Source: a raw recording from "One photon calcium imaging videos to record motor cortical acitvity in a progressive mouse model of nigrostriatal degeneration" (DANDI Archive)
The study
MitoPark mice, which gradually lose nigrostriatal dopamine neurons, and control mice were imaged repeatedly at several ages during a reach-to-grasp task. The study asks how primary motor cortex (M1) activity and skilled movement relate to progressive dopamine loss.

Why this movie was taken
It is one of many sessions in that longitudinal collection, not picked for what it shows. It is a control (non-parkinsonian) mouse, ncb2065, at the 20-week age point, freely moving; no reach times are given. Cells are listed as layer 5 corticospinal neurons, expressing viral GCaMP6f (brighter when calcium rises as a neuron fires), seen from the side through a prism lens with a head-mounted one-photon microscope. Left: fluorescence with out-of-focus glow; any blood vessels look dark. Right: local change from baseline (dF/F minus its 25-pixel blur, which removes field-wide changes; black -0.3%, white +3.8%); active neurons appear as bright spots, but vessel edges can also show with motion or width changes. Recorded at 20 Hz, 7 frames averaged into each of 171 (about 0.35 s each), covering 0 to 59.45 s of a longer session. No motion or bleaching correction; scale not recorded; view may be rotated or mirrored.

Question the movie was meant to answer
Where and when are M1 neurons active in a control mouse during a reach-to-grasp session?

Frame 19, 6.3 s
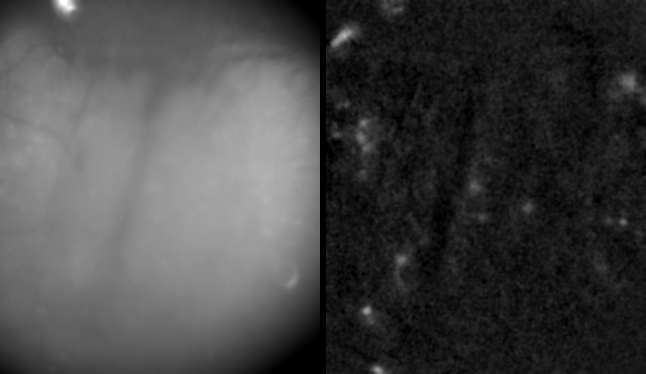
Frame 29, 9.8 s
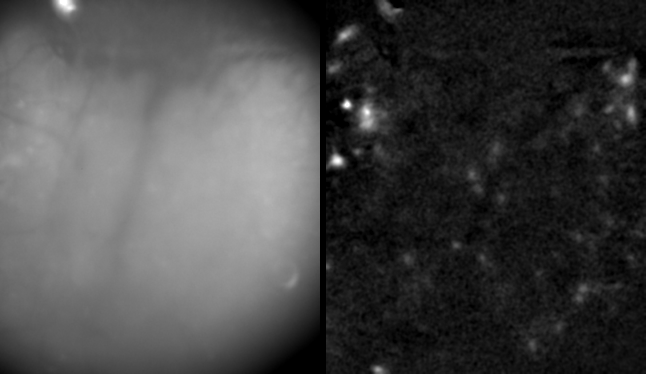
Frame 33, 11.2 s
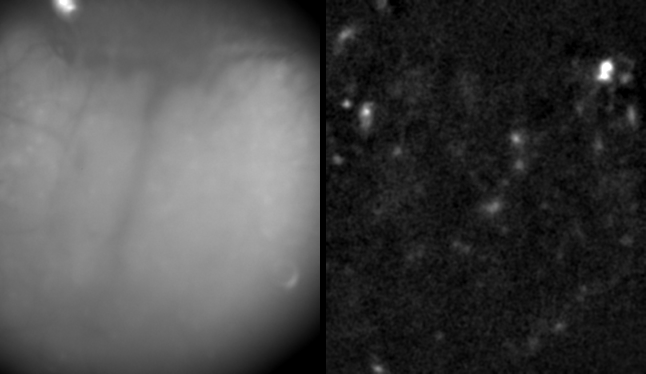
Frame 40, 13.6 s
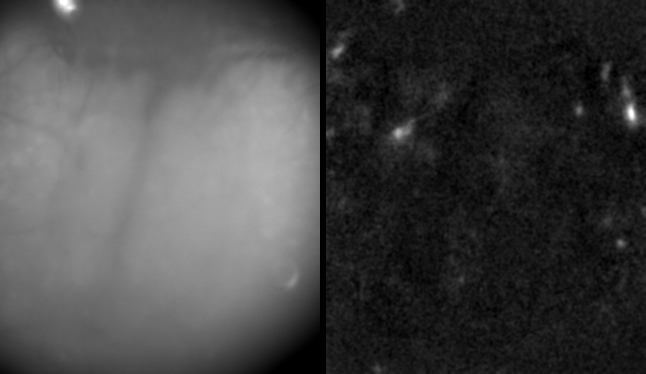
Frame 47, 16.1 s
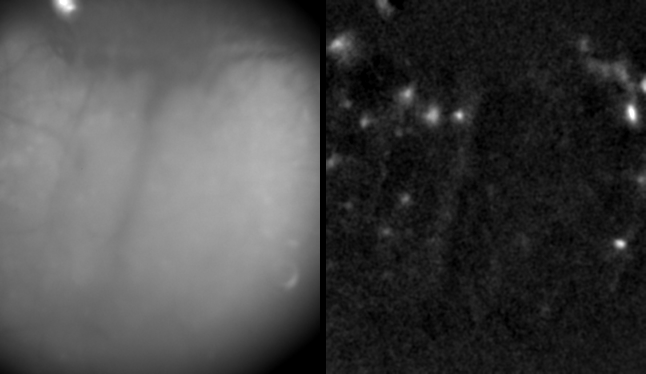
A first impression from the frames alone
The spatial pattern at 6.3-6.6 s seems to return at 50.7-51.4 s. Seen: several sites coincide in both episodes. They are a hazy signal at the broad-vessel neuron, a weaker body just deep to it, a mid-field soma farther from the vessel, a soma between the vessels lower down, and the lower thin-vessel-side soma. The broad vessel is dark with one bright flank both times. The left-margin cluster is not shared: a different group is lit in the second episode. The notes describe the two episodes separately. The vessel also darkens at 13.3 and 34.3 s without this set lighting up, so that displacement alone does not seem sufficient. Inference: a recurring corticospinal ensemble tied to a similar movement or posture. The main alternative is a tissue shift, perhaps in depth, that brings the same resting somata into focus.

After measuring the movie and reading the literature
A few neurons fire together twice, possibly by chance
In a one-minute recording from a control mouse's motor cortex, seven of the roughly twenty sites active at about 6.5 s were active again at about 51 s; the flashes look like real nerve-cell activity and not tissue shift, but most tests cannot tell this repeat from chance.

Two tests the claim needs could not be run: alignment to behaviour, and identification of corticospinal cells. The main test that was run, recurrence against chance, mostly came out unsupportive.

What is seen is real. The five sites named by the first reader brighten at frames 18-21 and again at 145-148, with one more on the right. Counted over the field, 7 of the 20 sites active in the first episode and the 24 in the second are shared, where 2.7 would be expected. Four of the five named cells stand 7-14 robust deviations above rest after non-rigid registration, with matching shapes. The fifth, beside the broad vessel, barely changes. Three of four core cells also rise faintly at frames 66-67.

The worry that tissue shift brings resting cells into view is largely answered. Both episodes ride on a leftward vessel shift of 0.5-0.7 pixel, but in eight other frames with a shift of at least 0.46 pixel none of the four core cells is active. Resting structure is not sharper in either episode, across the field or around the three core sites where the local test works. Neural calcium transients are the best explanation; this is inference, with high confidence.

A recurring ensemble is not shown. Shifting each trace independently gives an equally good best pair in 12% of data sets by overlap, and the all-site window correlations, the z-score overlap and the hypergeometric score range from 0.39 to 1.0. One stricter, post-hoc peak test gives 0.005-0.05 at one-frame tolerance but 0.11-0.29 at two. Four cells keep the same lag, yet over all seven shared sites the order is no better than chance (p 0.33). Other pairs of moments match as well or better. The tests are weak: a planted five-cell repeat was missed, so a small ensemble is not excluded.

The movement reading is untested. Both episodes coincide with a leftward shift, but 38% of frames lie near one, and fewer events occur around such shifts than on average. The corticospinal label is too wide for this movie, because GCaMP6f was expressed in excitatory cells and corticospinal cells were marked in red.

Two of five other movies contain a pair of moments that beats shuffles, so recurrent co-firing is not special to this mouse. The source paper, the nearest work opened, already describes reach-linked clusters and stable subsets; ordered activity of corticospinal neurons across repeated pulls is also known. Averaging to 0.35 s and the 59 s excerpt limit timing and power but did not create the spots. The coincidence is real, ordinary in kind and statistically unproven.

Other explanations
1. Lateral tissue shift: ~3%. For: both episodes ride a leftward shift. Against: 8 of 8 other shifted frames leave the core below z 5; spots persist after registration. Both episodes falling on a leftward excursion is not itself telling: 38% of frames lie within 2 frames of one, so 14% by chance. 
2. Axial or local focus shift: ~4%. For: depth was not recorded, and the local test is uninformative at 2 of 5 sites: noisy at (158,216) (sd 0.19), insensitive to blur at (272,256). Against: whole-field gain 0.99 and 1.01 (session 1.011+-0.014; 0.8 px blur 0.951); local gain at the other three sites is 0.97-1.00, not raised, and gain against trace r is -0.09 to -0.16; mid-field has almost no resting image. 
3. Chance overlap: ~60%. For: p values above; other pairs match as well or better (frames 22/68: 8 sites; 31/81; 33/82). Against: 7 shared versus 2.7 expected, and the +-1 frame test. That pairwise expectation ignores both the choice of pair and slow traces. 
4. Ensemble specific to one movement or posture: ~10%, inside the 33% shared drive. For: similar vessel shift. Against: field-wide event counts are lower, not higher, around leftward excursions (5.6 versus 7.8 per window), although 11 and 9 at these two. Behaviour untested. 
5. Corticospinal identity: untested; CaMKII-driven GCaMP labels excitatory cells generally.

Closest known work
PMC13252005 (opened), nearest: same data set; reach-linked clusters with their own peak times and a small stable CSp subset. It differs in being reach-aligned and pooled over trials and sessions. PMC10175564 (opened): corticospinal neurons activated in temporal sequence on successful precision pulls, slight rise in correlation across movements; differs in task and trial averaging. PMC10601372 (opened): a fraction of L5a IT neurons with high trial-to-trial correlation for a lever pull; differs in cell class and head-fixed two-photon imaging. PMC9620742 (abstract in search only): most layer 5B responses are movement-invariant, so a repeat need not mean the same movement. PMC6757377 (abstract only): corticospinal functional ensembles. LEFT AS NEW: only this unaligned example of 7 sites in one mouse, not shown to exceed chance.

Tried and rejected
Displacement tracking (validated on a known +1,-0.6 px shift), non-rigid registration and motion regression: did not remove the spots. Displacement-matched frames: 0 of 8 light the core. Focus proxies, global and local: no gain in sharpness. Order over all seven shared sites: not significant; I dropped my earlier statement that the order is kept. Whole-image correlation of 19 and 147 is 0.39, exceeded by about 2% of far pairs; with edges and listed sites masked 0.22, exceeded by 6%, so the rest of the field adds little. Hypergeometric score is in the top 0.6% of far pairs but p 0.96 against the shuffled maximum. Peak-sharing with other settings favours other pairs (31/81; 24/69; 33/82, p 0.026 at a lower threshold; 35/83, p 0.011 at +-3 frames). 
RAW DATA PROCESSING: averaging 7 frames limits timing to 0.35 s and blurs within-frame motion, so order finer than one frame cannot be read. The blur-subtracted dF/F can turn motion into vessel edges, but the spots are also in registered left-panel data. The 59 s excerpt of a ~23 min session gives few events per cell, which weakens every chance test. No cells come from the projection itself, but a one-photon field can mix depths. One script printed nothing and was redone.

